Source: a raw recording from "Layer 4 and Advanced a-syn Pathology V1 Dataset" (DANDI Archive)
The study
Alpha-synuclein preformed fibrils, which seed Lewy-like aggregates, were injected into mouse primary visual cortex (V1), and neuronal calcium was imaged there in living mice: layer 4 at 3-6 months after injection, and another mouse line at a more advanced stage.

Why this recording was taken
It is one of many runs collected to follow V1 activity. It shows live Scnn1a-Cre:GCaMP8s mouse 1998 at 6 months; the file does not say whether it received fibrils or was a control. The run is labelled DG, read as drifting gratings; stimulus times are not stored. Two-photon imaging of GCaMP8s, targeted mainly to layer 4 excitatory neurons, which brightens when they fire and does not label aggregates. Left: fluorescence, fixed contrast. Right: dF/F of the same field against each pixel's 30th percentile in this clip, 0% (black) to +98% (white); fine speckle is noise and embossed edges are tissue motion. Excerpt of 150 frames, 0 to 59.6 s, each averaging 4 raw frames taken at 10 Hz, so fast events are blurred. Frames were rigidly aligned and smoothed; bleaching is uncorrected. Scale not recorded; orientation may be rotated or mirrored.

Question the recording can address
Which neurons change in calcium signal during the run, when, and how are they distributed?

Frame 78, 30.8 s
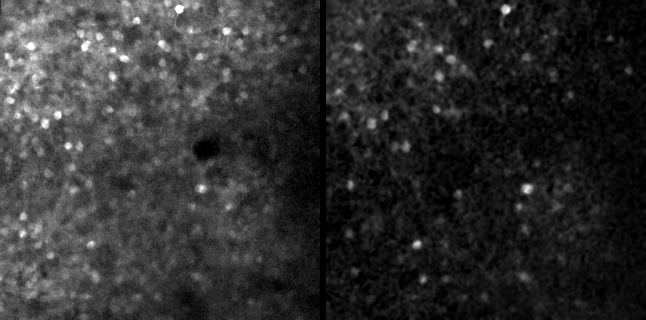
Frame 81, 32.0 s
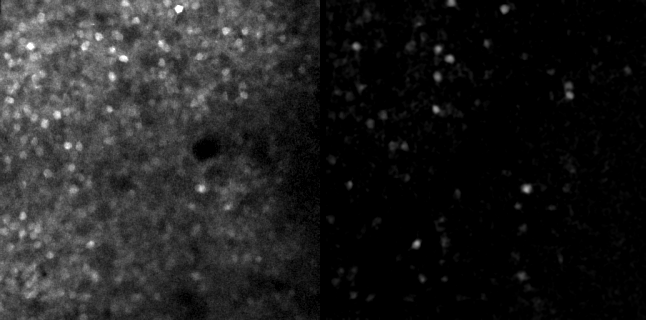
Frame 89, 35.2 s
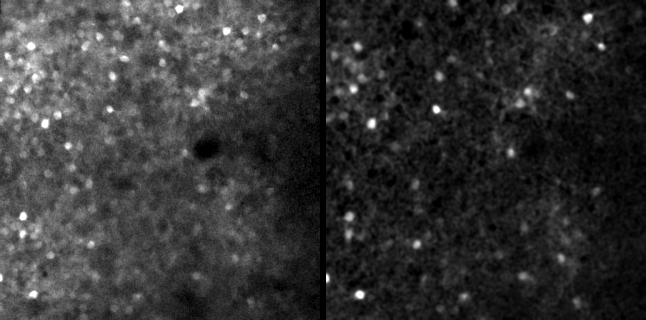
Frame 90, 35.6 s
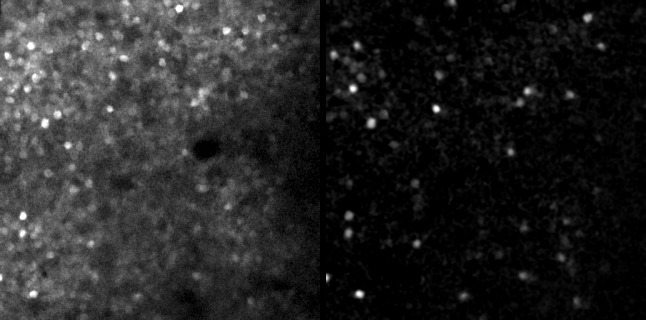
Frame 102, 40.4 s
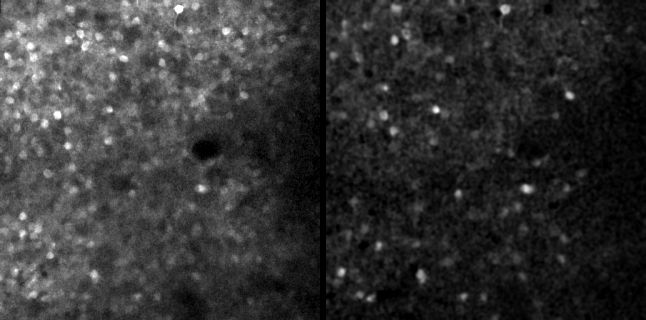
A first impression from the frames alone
Much of one scattered ensemble returns 8 s later, after a different set fires in between. Seen: in the close-ups at 30.8 and 38.8 s, about eight sites match one for one: two left-hand neighbours, the left-central core soma, the lower-left soma, one mid-field soma, the strong soma below the vessel and two fainter cells under it. Three of these stay on or nearly so in between. The below-vessel soma and its two fainter companions are largely absent or weak at 34.0-35.6 s, when cells above and beside the vessel are active, and then return together. The set is still recognisable at 40.4-40.8 s. The notes stress turnover and do not report this repeat. Inference: a stimulus may have repeated two 4 s cycles later, or a coupled ensemble may have been reactivated; a return to the same focal depth is also possible. The sites were picked by eye after looking, so chance overlap must be measured.

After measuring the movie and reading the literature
Part of a scattered cell group fires again
In one recording of mouse visual cortex, 28 of the 66 scattered neurons that lit up at about 30 seconds lit up together again about 7.3 seconds later, roughly twice as many as chance predicts, while the burst in between shared cells only at chance level; what made them return is not known.

Layer 4 neurons in mouse visual cortex respond to gratings, so cells with shared tuning should light up together whenever a suitable grating returns. The first reader saw a scattered set of cells at 30.8 s come back at 38.8 s with other cells active between. The test that would name the cause, alignment to the stimulus log, cannot be run: no log is stored.

A partial return is seen. Among 304 active cells, 66 step up at 30.4 s and 28 of these step up again at 37.6 s, where 15.3 are expected given each cell's event count and each burst's size. This exceeds a correction over all 91 pairs of bursts and holds in eight analysis settings. The burst between shares only chance numbers with either. Persistence explains 10 of 26 shared cells in the stricter set, yet 18 of 43 non-persistent cells still return (p 0.001). The cell below the vessel goes 0.85, 0.08, 0.97 dF/F.

Several results narrow the claim. Fewer than half of the first group returns. A fixed-clock analysis did not pass correction (13 cells versus 8.2), nor did the shift-based movie-wide test. Members already fire at 26.4 s, and the 18 cells shared by 26.4 and 30.4 s recur not only at 37.6 s (11 of 18) but also near the start of the clip (10 of 18 at frame 7, 8 at frame 16). The 38.8 s return is thus one of several. The delay is 7.3 s, not 8, and the likeness at 40.4 s is partly decay.

Could processing have made it? Averaging four raw frames blurs onsets to 0.4 s but cannot choose the same cells twice. The excerpt covers 60 of 150 s, so it limits how many returns are seen. A single optical plane is the real weakness: overlap correlates with a texture-based depth proxy (rho 0.40), and adjusting for it drops this pair to rank 7 of 91. The proxy may contain activity, and non-responding cells hardly change, so I think focus is a minor contributor.

A repeated or similar grating is my best guess (about 60%). A 4 s rhythm appears in 4 of 5 grating runs and not in the spontaneous run. But this pair's lag misses two cycles by 0.7 s, and distant repeats occur in 3 of 4 other grating runs and also in the one spontaneous run. Internal reactivation is therefore not excluded. Treatment is unknown, so nothing bears on synuclein.

The nearest work read, PMC11015011, already describes repeated V1 ensembles during gratings in layer 2/3. Only the layer 4 instance is new, and it is ordinary.

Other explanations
1. Internally generated or state-driven reactivation. Test needed: stimulus log, running or pupil record; none available. For: lag off the 4 s clock, three events within 12 s, one repeat in the spontaneous run. Against: closeness to the grating rhythm. About 22%.
2. Focal depth. Test run, mixed. For: overlap correlates with quiet-pixel texture similarity over 91 pairs (rho 0.40), and adjusting for it weakens the pair to rank 7 of 91. The texture measure may itself carry activity. Against: lateral shifts within 0.5 px; texture match 77/95 is 0.028, rank 15 of 91; 77/95 non-responders step 0.024 and 0.012 vs 0.31 and 0.28 in shared cells (groups chosen by response, so partly circular); fast-rise, slow-decay traces. About 9% as main cause.
3. Persistence. Explains 10 of 26 shared cells, not the 18 of 43 non-persistent cells that return. About 3%.
4. Chance plus selection by eye. Beats correction over 91 pairs in eight settings, but not in the fixed-clock version. About 6%.

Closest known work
Nearest: PMC11015011 (passages read): mouse V1 layer 2/3, random repetitions of gratings in eight directions; statistically significant repeated population patterns encode orientation. Same: a scattered group repeatedly activated in a grating run. Differs: layer 2/3, stimulus times known, many repeats. What is left as new here is only an instance in a layer 4 line.
PMC8376248 (passages read): V1 layer 2/3 ensembles in spontaneous and evoked activity, Jaccard similarity and shuffles, recurring over weeks. Same: recurrence beyond shuffle, also without changing stimuli. Differs: layer, stimulus log.
PMC7092962 (passages read): about 90% of layer 4 cells respond to gratings. Supports the tuning account; the passages read do not analyse ensemble repeats.
PMC8643497 (passages read): striatal alpha-synuclein fibrils, somatosensory layer 2/3, raised activity and synchrony. Differs in area, layer, question.
PMC6971207 (passages read): Scnn1a-Cre layer 4 calcium imaging with gratings; plasticity with familiarity, not ensemble recurrence.

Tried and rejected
Frame-by-frame similarity with circular shifts: quiet frames correlate spuriously and the shift null does not keep population bursts; under these nulls the target (z 7.1) did not exceed the movie-wide null maximum (95% at 11.8), though it did exceed the null maximum for lags of 15-25 frames (5.6). Fixed-cycle windows gave the weaker results listed above. Peak-aligned windows with margin-preserving swaps were adopted after these, so the choice of method was not blind; as a working check they also detect the 81/110 pair in 16238885 (11 cells vs 2.0, z 6.0). Matching the sister run 16239389 to this field gave a weak peak (0.22) and was not pursued. The lag-modulo-cycle test returned no value for two pairs near the clip edge (7/24 here, 5/51 in the spontaneous run).

